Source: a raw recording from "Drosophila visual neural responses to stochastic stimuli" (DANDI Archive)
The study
The authors altered ion channel expression in single cell types of the fly's motion-detection circuit, to ask how the timing of excitatory and inhibitory inputs sets the speed tuning of motion detection. The direction-selective T4 cells (light edges) receive excitation from Mi1 and Tm3 and inhibition from Mi4 and CT1.

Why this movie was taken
It is one of many recordings collected to measure the responses of individual cell types in control and manipulated flies; it was not chosen for what it shows. A living female Drosophila overexpresses the potassium channel slowpoke in Tm3; other files show controls or slowpoke RNAi. Tm3 neurons in the optic lobe carry GCaMP6f (brighter when calcium rises), imaged by two-photon at 930 nm. One grey fluorescence panel; scale not recorded, orientation may be rotated or mirrored. The session used visual stimuli, but what was shown in this clip and when is not stored; horizontal stripes or uniform flicker are probably stray stimulus light. 195 frames, 0 to 59.69 s of the clip, each averaging 4 raw frames (about 0.31 s, assuming 13 Hz; the series header says 3 Hz). It is an excerpt (raw frames 9413-10192 of 11577), smoothed, with fixed contrast. Stored frames appear already motion-corrected; black margins and jumps can remain, and 12 strongly shifted raw frames were moved back. Bleaching is uncorrected.

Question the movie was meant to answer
Does fluorescence in the labelled Tm3 neurons change over the clip, and if so where, when and how fast, as distinct from movement, focus change or stray light?

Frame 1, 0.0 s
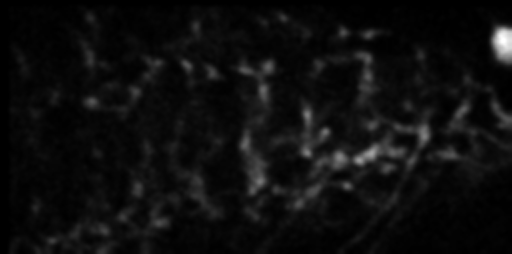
Tm3 neurons are relays in the fly's ON motion pathway, seen here in a living brain as slender columnar processes with knotted swellings along them. In other work, each Tm3 cell takes input in the medulla, largely from L1, depolarizes when light increases, and releases acetylcholine onto T4 dendrites in the deepest medulla layer before continuing to the lobula. Its excitation arrives alongside that of Mi1 and is set against inhibition from Mi4 and CT1, so the time course of Tm3's voltage helps determine which speeds T4 prefers.

Here Tm3 overexpresses slowpoke, a potassium channel opened by calcium and depolarization; extra channels would be expected to repolarize the cell sooner and perhaps shorten its calcium signal. GCaMP6f reports that calcium, mostly in the neurites.

At this moment the neurites are mostly dim, with brighter swellings at two or more depths that are probably layered arbors, and thin unbranched fibres leaving the deeper band that are probably axons. The intense round body at the tissue edge may be a soma, possibly one with high indicator load or in poor health. One frame cannot separate calcium from indicator amount or focus, so the cells' activity is still unknown; synchronous brightening across columns would suggest a shared light response.

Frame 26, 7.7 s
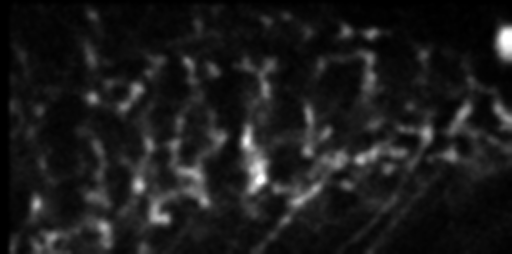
Calcium probably rises in many Tm3 neurites at once, most strongly in the deeper arbors of neighbouring columns. These arbors are dim through 1.2 s, brighten steeply by 2.5 to 2.8 s, are brightest around 3.7 to 5.2 s, and have lost only about a tenth of that by 7.7 s. The stoutest process roughly keeps its outline as it brightens, which favours calcium entry during depolarization. The deep arbors gain about threefold, whereas the distal arbors and the deep band gain about twofold and the gaps between columns stay dark, arguing against a uniform rise in stray light.

Focus explains some of it, though: branches change shape, a crossbar joins two columns, and another probable axon emerges from the deep band as the tissue shifts slightly. Some of the gain may therefore be neurites moving into the plane.

If it is calcium, the seconds-long plateau suggests sustained or repeated drive, perhaps from light, as GCaMP6f itself decays within about a second. Without stimulus timing or a control fly, slowpoke's effect cannot be judged.

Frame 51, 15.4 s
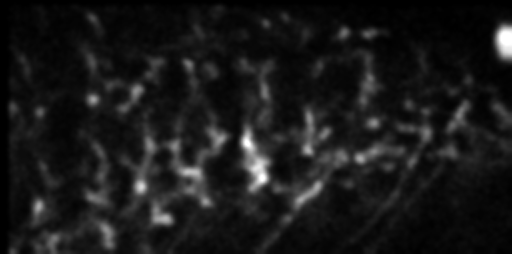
The Tm3 neurons show no new shared calcium rise over these eight seconds; the changes are slow and opposite in neighbouring neurites. The crossbar between two columns fades gradually, as do nearby distal branches and parts of the deep band toward the soma-like body. Meanwhile a small swelling just above the deep band becomes distinct by about 11.7 to 12.9 s, and faint new processes appear beside fading ones. Such mixed, gradual exchange is better explained by the tissue drifting slowly through the focal plane than by depolarization, which should recruit columns together and faster. Bleaching may add to the fading but cannot bring new branches into view.

The stoutest deep arbor stays bright throughout, now about ten seconds after it brightened. GCaMP6f would hold that level only if calcium stayed raised, so either these cells are tonically driven or, as now seems at least as likely, the earlier rise that I called probable calcium was partly a lasting change of plane. No rapid decay appears from which slowpoke's effect could be judged.

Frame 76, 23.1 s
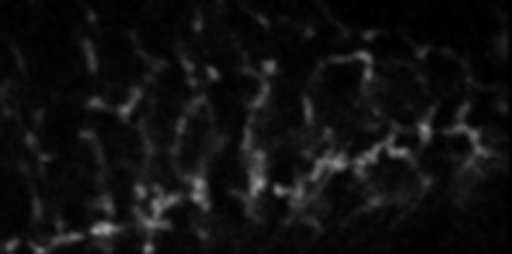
The Tm3 neurites lose a quarter to a half of their signal together between about 17.5 and 20.3 s, before the slice of tissue changes. Deep arbors, the deep band and the distal branches all fade while keeping their layout, the stout deep arbor somewhat less than the distal ones. A shared fall in calcium after some fifteen seconds of elevation is therefore plausible, although reduced excitation, or a focus loss too slight to alter the layout, could look similar. The soma-like body is too bright to show whether it takes part.

The plane then shifts abruptly. From 20.6 to 21.2 s a different set of branches replaces the old one: the soma-like body begins to fade, the oblique probable axons are largely lost, and the deep band emerges as a more continuous, knotted layer of arbors, while a looping distal branch sharpens. Losing a soma-like body while gaining branches needs a shift in depth, probably from movement of the brain or refocusing, not altered calcium.

The arbors stay dim to 22.8 s and then brighten across columns by about a third within 0.3 s, in their new layout. That could be a calcium rise, but the plane may still be settling. The stout arbor's fading cannot be read as slowpoke-driven repolarization.

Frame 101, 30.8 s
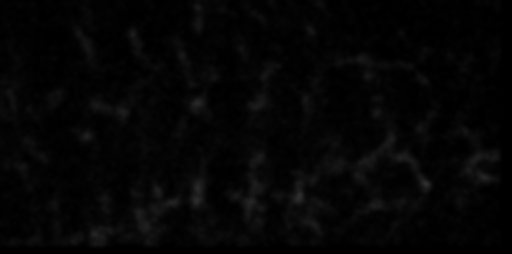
Tm3 calcium probably stays raised across many columns for about five seconds and then falls together, interrupted by a jolt of the brain. The arbors keep their layout as they brighten from 23.1 to about 24.3 s and hold that level to 25.5 s, which fits a shared calcium elevation.

Between 25.8 and 26.2 s the tissue jumps sideways by about a third of the spacing between columns, and it is back near its old place by 27.1 s. The arbors look smeared at the start and end of this jump, so their apparent breaking up at 27.1 s is mostly movement. Once it settles, thinner branches and fibres beneath the deep band are clearer and the stout arbors weaker, so the plane has also changed in depth.

The neurites are still bright at 28.0 s in this new layout. They then dim together, below half within about a second and to roughly a third by 29.5 s, with the remaining branches in the same arrangement and no further sideways shift. A shared loss of excitatory drive, with GCaMP6f releasing calcium over about a second, fits best. Reduced laser excitation could look similar, since arbors and probable axons dim together. Without stimulus timing neither the fall nor its speed can be tied to light or slowpoke.

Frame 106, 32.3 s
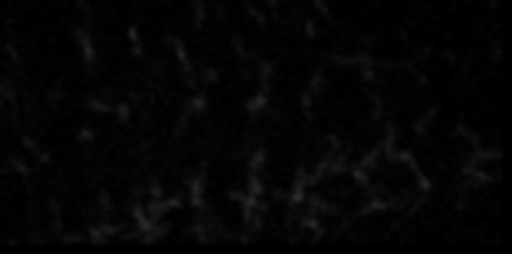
The Tm3 neurites stay in the dim state they entered around 29.5 s, with no sustained recovery of calcium. Arbors in the deep band and the slender distal processes dip together at 31.1 s, brighten slightly at 31.4 to 31.7 s, then fall back by 32.0 to 32.3 s while keeping their layout. A flicker this small and brief, shared by every compartment, could be a weak synchronous calcium transient. Small movements or fluctuating excitation explain it equally well, so I would not count it as a response.

The slice itself appears stable. Single branches, such as the crosspiece of the distal arch, come and go from moment to moment, but frames two seconds apart resemble each other almost as closely as neighbouring ones and the tissue does not slide, so these are fluctuations of a weak signal rather than drift.

About three seconds after the steep fall, GCaMP6f should have released most of its calcium, so the persistent dimness could be the cells' resting level, although lasting reduced excitation would look similar. Slowpoke's effect still cannot be judged.

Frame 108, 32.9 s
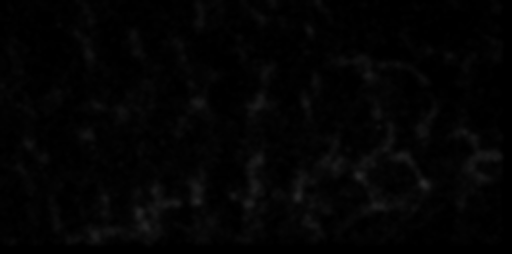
The Tm3 neurons show no calcium response here; they stay in their dim state, and the same slice of their branches remains in view. Deep arbors and distal processes dim together slightly by 32.6 s, a dip about as small as the earlier flicker, and do not recover as a group.

At 32.9 s the oblique branch joining one deep arbor to its neighbour looks interrupted, while the hooked process at the far edge is a little clearer. Differences of this size occur between any two frames of this dim period, and the tissue has not slid sideways, so they are better read as fluctuation in a faint signal than as branches moving out of the plane or as calcium entering single neurites.

A stable layout more than three seconds after the steep fall makes it more likely that this dimness is near the resting calcium level, although reduced excitation would look the same.

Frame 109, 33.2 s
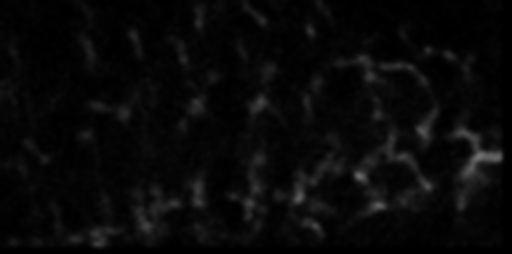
The Tm3 neurons abruptly leave the dim state they had held since about 29.5 s: neurites brighten two- to threefold within about 0.3 s, and the process at the far edge about fivefold, far beyond the earlier flicker. Deep arbors, the distal arch and slender distal processes gain together in their previous layout, while the spaces between them stay dark, which argues against stray light. A synchronous calcium rise across columns fits well, since GCaMP6f can respond this quickly to depolarization.

The far-edge process appears to change form, from a thin hook to a stout fork with a descending limb. The same fork with the same limb was already there around 28 s, before the cells went dim, so its return is better explained by calcium refilling branches that had been too faint to see than by new tissue entering the plane. The fragments beyond the arch were likewise visible then. A small movement could still add to the gain, but none is needed, and restored laser excitation would not favour one process so strongly.

Whether the brightness then decays will help separate these; slowpoke's effect remains unreadable.

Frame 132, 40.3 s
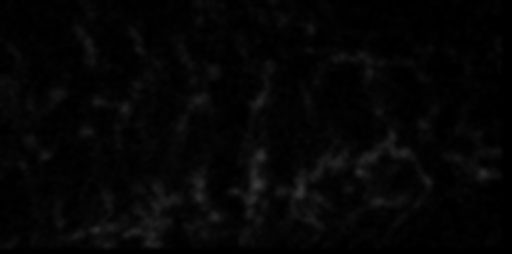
Calcium probably rises across the Tm3 columns and stays up for about five seconds before falling, the strongest case so far for a shared response. From 33.2 to 34.5 s, deep arbors and distal processes roughly double in brightness; they dip slightly near 35 s, regain it by 36.6 s and hold it to 38.2 s. They then lose about a third within 0.3 s and half by about 39 s, and are dim by 40.3 s. Branches keep their layout through the rise and fall, as calcium entry and clearance would allow. The fork at the far edge gives up about a third of its brightness by 35 s, then holds until it fades with the rest, beginning at 38.2 s.

In other work Tm3 is band-pass, its response to a brief stimulus decaying back to baseline (PMC7069908), so a plateau would need repeated drive, perhaps a fluctuating stimulus. This rise and fall follow those near 23 and 28 s by about ten seconds, which hints at a recurring cause. The tissue slides sideways by a few per cent of the column spacing only after 39 s, once the fall is well under way, so movement is unlikely to have started it. The decline is compatible with GCaMP6f clearance, but cannot reveal slowpoke's effect without a control.

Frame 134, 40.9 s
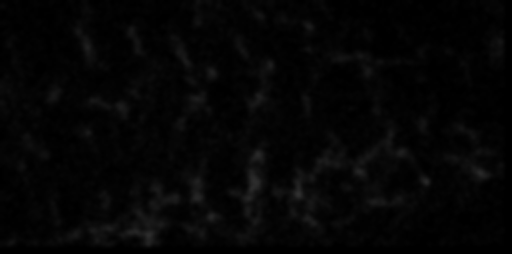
The Tm3 neurons show no new shared calcium response and stay in the dim state reached after the fall that began near 38 s. Deep arbors and distal processes dim together a little at 40.6 s, then partly recover at 40.9 s, a dip no larger than the earlier flicker.

The recovery looks uneven, with several slender, oblique distal processes clearer at 40.9 s and the distal arch and looped deep branches less so. Neighbouring frames of this dim period differ about as much as distant ones, so faint signal and slight jitter suffice; neither a new plane nor separate input to single columns is needed. The tissue does sit a few per cent of the column spacing to one side of its place in the bright phase, a shift already present at 40.3 s.

The stout deep arbors keep their layout, so this dimness may be near resting calcium, as also seemed possible after 29.5 s, but reduced excitation would look similar. Slowpoke's effect remains unreadable.

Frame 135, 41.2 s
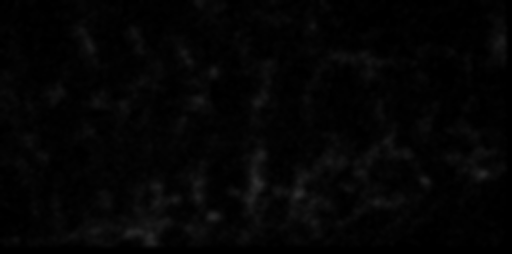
The Tm3 neurons remain in their dim state with no new calcium response. Most distal processes and looped deep branches fade slightly within 0.3 s, undoing much of the small recovery at 40.9 s, so that recovery was flicker rather than the start of a rise.

A small swelling in the deep band and a patch at the far edge do not fade with the rest. The patch lies at the limit of the imaged field, where the soma-like body was seen until about 22 s, so it may be that body's margin edging into view. The other differences are no larger than those between any two frames of this dim period, and the sideways offset of the tissue is unchanged, so they do not show a change of plane or separate input to different columns.

The stout deep arbor keeps its outline and only softens. More than two seconds after the steep fall, GCaMP6f should have cleared most of its calcium, so low resting calcium remains plausible but unproven.

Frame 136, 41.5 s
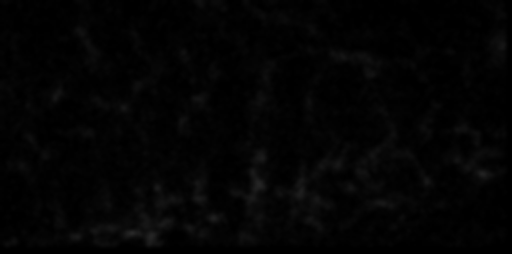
The Tm3 neurons stay in their dim state and lose a little more brightness, about a fifth, with no new calcium response. Most deep arbors soften together, and the small deep-band swelling that held steady at 41.2 s now dims too, so its sparing was probably flicker rather than independent input.

The stout deep arbor and the distal arch look patchier, as expected when fewer photons come from the same branches. The overall layout and the tissue's slight sideways offset are unchanged, so no rearrangement or new plane needs to be assumed. A small residual fall in calcium may contribute, but the change is within the flicker seen throughout the dim state, and neither a resting level nor slowpoke's effect can be read from it.

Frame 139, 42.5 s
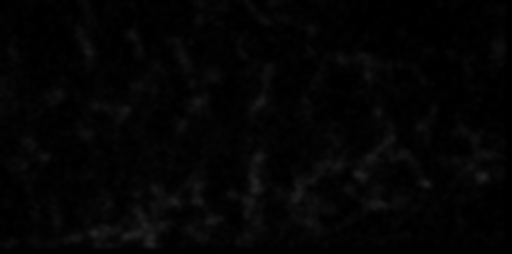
The Tm3 neurons show no lasting calcium rise and stay in their dim state while the tissue slides back toward its earlier place. By 41.8 s the neurites regain the fifth they had lost, three slender, oblique distal processes among them, then soften again by 42.5 s, a change no larger than earlier flicker. A weak shared calcium transient could contribute, but need not.

Between 41.5 and 42.5 s the small sideways offset that appeared near 40 s largely disappears. The arbors do not brighten with this return, so being slightly displaced was not what kept them dim, and low calcium becomes the likelier reason, with reduced excitation as the alternative. The branches keep their overall layout, and the oblique processes' fading and return amount to fluctuation of a weak signal. The stout deep arbor's upper swelling rejoins its shaft at 41.8 s, so its separation was not structural. Slowpoke's effect remains unreadable.

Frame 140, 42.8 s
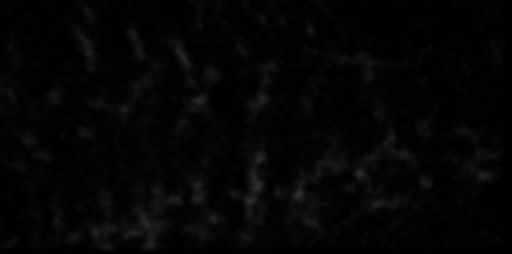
The Tm3 neurons show no clear calcium response and remain in their dim state, now more than four seconds after the steep fall. The stout deep arbor, neighbouring swellings and three slender distal processes brighten together by about a fifth, regaining what they lost at 42.5 s. A weak shared calcium transient could do this, but the gain is within the earlier flicker, and one frame cannot show whether it will last.

The layout is otherwise unchanged. Interruptions along the zigzag branch and the deep band are of the size seen between any two frames of this dim state, so they do not show branches leaving the plane. The tissue is also close to the position it held during the last bright phase, yet the neurites are several-fold dimmer than then. Position alone therefore does not account for the dimness; low calcium, or weaker excitation, is needed. Slowpoke's effect remains unreadable.

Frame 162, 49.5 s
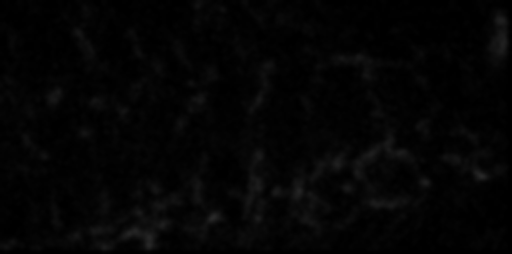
Calcium probably rises again across the Tm3 columns, repeating the episode of about 33 to 39 s. Deep arbors, the distal arch and slender processes brighten three- to fivefold between 42.8 and 44.9 s, less smoothly than before, dip around 45.5 to 46.2 s, partly regain it by 47.1 s, weaken by 48.3 s and are dim again by 49.5 s. Most branches keep their layout, as calcium entry would allow. Onsets near 23, 33 and 43 s and falls near 28, 38 and 48 s point to a drive recurring every ten seconds, on for about five, probably a repeated stimulus. A control fly in the same dataset brightens and dims on the same rhythm.

Some movement accompanies the cycle. The fork at the far edge returns with the brightening and fades before its neighbours, while the tissue starts to slide slightly after 46.8 s. A patch at the limit of the field appears by about 45 s, where the soma-like body lay until 22 s, and stays bright as the arbors dim, so reduced excitation alone cannot explain the fall. It may be that body's margin entering view, or a compartment clearing calcium more slowly. Slowpoke's effect on the decay remains unreadable.

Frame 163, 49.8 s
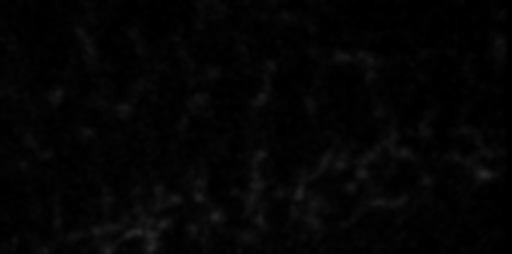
The Tm3 neurons stay in their dim state, and no new calcium response begins. The stout deep arbor and the slender distal processes keep their places and hold almost the same level as at 49.5 s, so GCaMP6f has probably released most of its calcium after the fall that began near 48 s. Slightly reduced excitation would look much the same.

The patch beyond the arch, which had stayed bright while the arbors dimmed, now loses more than half its brightness within 0.3 s. It lies at the limit of the imaged field, where the soma-like body was seen until about 22 s, so a slight movement could carry it out of view; later calcium clearance is possible but would rarely be this abrupt. The tissue has slid a few per cent of the column spacing since the bright phase. Gaps in the loop of deep branches are no larger than the fluctuation expected from so faint a signal, and do not show branches joining or parting. The decay cannot be used to judge slowpoke.

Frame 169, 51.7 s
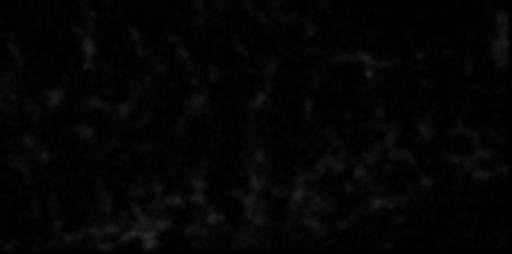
The Tm3 neurons stay in their dim state, now more than three seconds after the fall began near 48 s, with no shared calcium rise. The stout deep arbor and deep band hold a roughly steady level, so GCaMP6f has probably finished releasing most of its calcium, although reduced excitation could also keep them dim.

The branches in view are the same throughout. The deep loop, the oblique branch beside it and the slender distal processes look linked in one frame and beaded in the next, but frames two seconds apart resemble each other as closely as neighbouring ones. That is fluctuation of a faint signal, not neurites joining, parting or leaving the plane. The tissue slides back part of the way between 50.5 and 50.8 s, and the arbors do not brighten with it, so their dimness does not depend on that position.

The patch beyond the arch returns at 50.8 s, weakens, and is bright again at 51.7 s without the arbors following. It sits at the limit of the field, so slight movement in and out of view is the likeliest reason, which weakens late calcium clearance as the cause of its earlier dimming.

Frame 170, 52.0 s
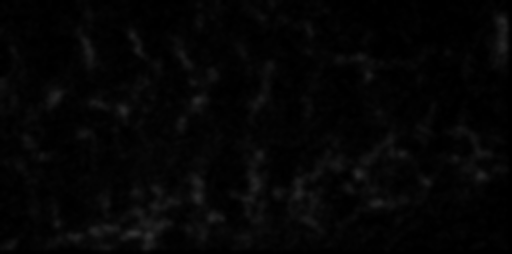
The Tm3 neurons stay in their dim state, about four seconds after the fall that began near 48 s, and no clear calcium rise begins. Taken together the neurites are about a fifth brighter than at 51.7 s, most visibly the three slender distal processes and a mid-depth swelling, while the stout deep arbor stays near its earlier level. A gain this small and brief is within the flicker of the dim state; it could be a weak calcium transient, but excitation or slight movement would do as well.

The layout is unchanged. The lost bridge beside one deep arbor and the opened ring of the hooked process are differences of the size seen between any two frames of this faint period, so they do not show another change of plane. The far-edge patch remains visible at the limit of the field and still does not track the arbors. Neither resting calcium nor slowpoke's effect can be read from this.

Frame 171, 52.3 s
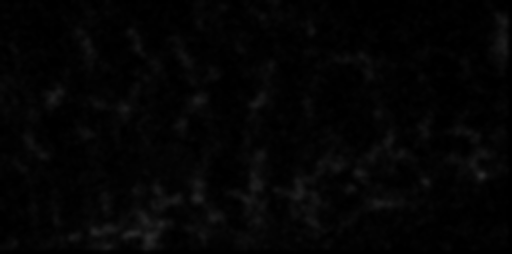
The Tm3 neurons return to their usual dim level after the slight brightening at 52.0 s, with no new calcium rise about four seconds after the last fall. The three slender distal processes and the mid-depth swellings lose what they had just gained while keeping their places, a change within the earlier flicker. The far-edge patch fades only slightly.

A gain and loss completed within 0.6 s at this size could be a weak, brief calcium transient, since GCaMP6f can follow such speeds in part, but fluctuation in excitation or slight movement is as likely. The faint segments that appear above one swelling and beside the deep arbor are no clearer than the fluctuation of the signal itself. The stout arbor still keeps its outline. Neither a true resting level nor an effect of slowpoke can be read from this.

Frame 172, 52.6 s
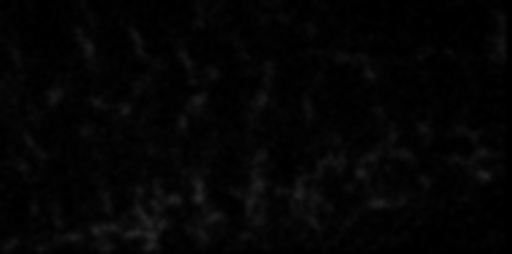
The Tm3 neurons remain in their dim state with no shared calcium rise, about four and a half seconds after the last fall began. The stout deep arbor and the deep band hold roughly their level. Two of the three slender distal processes stay clear, and the short segment below one mid-depth swelling becomes easier to see, so the dip at 52.3 s was not the start of a further decline.

Toward the far edge, the neurites only trade places. Two faint, short segments appear in the distal layer beyond the arch while the far-edge patch and the hooked process's upper limb weaken. The upper part of the deep loop looks more rounded, and the side branch beside the stout arbor fades. Such small, opposite changes within 0.3 s fit a slight shift in depth or flicker in a weak signal better than calcium entering single branches. Slowpoke's effect remains unreadable.

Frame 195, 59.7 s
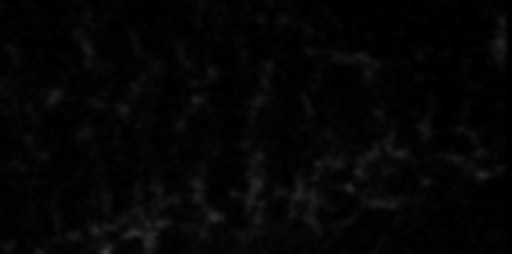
Calcium probably rises again across the Tm3 columns, in the same rhythm. Deep arbors, the distal arch and slender processes brighten three- to sixfold by about 54 s and peak near 55.4 s. They dip by more than a third at 56.3 s, recover to 56.9 s, weaken from 57.5 s, fall steeply by 58.5 s and are dim by 59.7 s. Rises near 23, 33, 43 and 53 s and falls near 28, 38, 48 and 58 s indicate a drive recurring every ten seconds, on for about five, probably a repeated stimulus; a control fly in the same dataset shows the same rhythm. Arbors keep their layout even while dimming, which argues against gross defocus.

Small movements follow the cycle, however. The tissue slides back into place at 53.2 s as the rise begins and away again from 58.2 s, by a few per cent of the column spacing. The far-edge fork again peaks early, at 53.8 s, and loses half its brightness by about 56 s; a more transient calcium response is possible, but movement could also thin it. The far-edge patch, where the soma-like body once lay, brightens with this episode and fades later than the arbors, so weaker excitation does not explain the fall well. Slowpoke's effect remains unreadable.

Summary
Tm3 neurons relay light-increment signals, largely from L1, to T4 dendrites, alongside Mi1 and against inhibition from Mi4 and CT1. Here they overexpress slowpoke, whose potassium current should hasten repolarization, and GCaMP6f reports their calcium.

Deep arbors brightened about threefold by 2.8 s and stayed bright for some fifteen seconds, although part of that rise came with a small change of plane. From about 17.5 s all neurites dimmed together in an unchanged layout; only then, at 20.6 to 21.2 s, did the plane shift, replacing a soma-like body with another slice of arbors.

Four regular episodes followed. Arbors and distal processes brightened together near 23, 33, 43 and 53 s, stayed raised for about five seconds, then fell near 28, 38, 48 and 58 s. A sideways jolt at 25.8 to 27.1 s interrupted the first; the other three are cleaner. The ten-second rhythm and conserved layout indicate shared calcium rises under a recurring drive, probably visual. A control fly in the same dataset shows the same rhythm, bright for about half of each cycle. Between episodes the cells were dim, with flicker but a stable slice of tissue.

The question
Largely answered. Fluorescence clearly changes across many columns, in deep arbors, the distal arch and slender processes. The best evidence is 33 to 39, 43 to 49 and 53 to 59 s: roughly three- to fourfold rises overall, the first abrupt at 32.9 to 33.2 s, and falls over one to two seconds. Dim and bright layouts match closely, which argues against gross loss of focus, and dark gaps during rises argue against stray light. The tissue does slide slightly in the dim phases near 40 to 42, 50 to 52 and after 58 s, but not at 29 to 33 s, and when it slid back at 42.5 s the arbors stayed dim. Movement matters most at 20.6 to 21.2 s, at 25.8 to 27.4 s and at the far edge. Stimulus timing is missing, and slowpoke's effect cannot be judged from one fly and one control without matched stimuli.

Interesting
1. Tm3 calcium probably stays raised for about five seconds per cycle, despite band-pass responses in other work (PMC7069908). The control fly also holds a plateau, so this is not evidence for slowpoke; repeated light increments could drive it. Moderately sure of the plateau, unsure of the dips within it. Align raw frames with the stimulus, and compare controls and slowpoke RNAi using identical steps and flicker.

2. The far-edge fork peaks early and fades before neighbouring arbors in the 33, 43 and 53 s episodes. It could be a faster-adapting compartment or a column stimulated at another time. However, it was brightest late in the 23 s episode, after the plane changed, and it tends to weaken as the tissue slides, so movement is a strong alternative. Low confidence. Map its receptive field while imaging volumes with a calcium-insensitive red marker.

3. A far-edge patch stays bright as arbors dim at 48.3 and 58.5 s. It lies where the soma-like body was seen until about 22 s, so it may be that body's margin, with slower calcium clearance or simply edging into view. Low confidence. Trace it in a stack, and repeat with the red marker to separate calcium from movement.

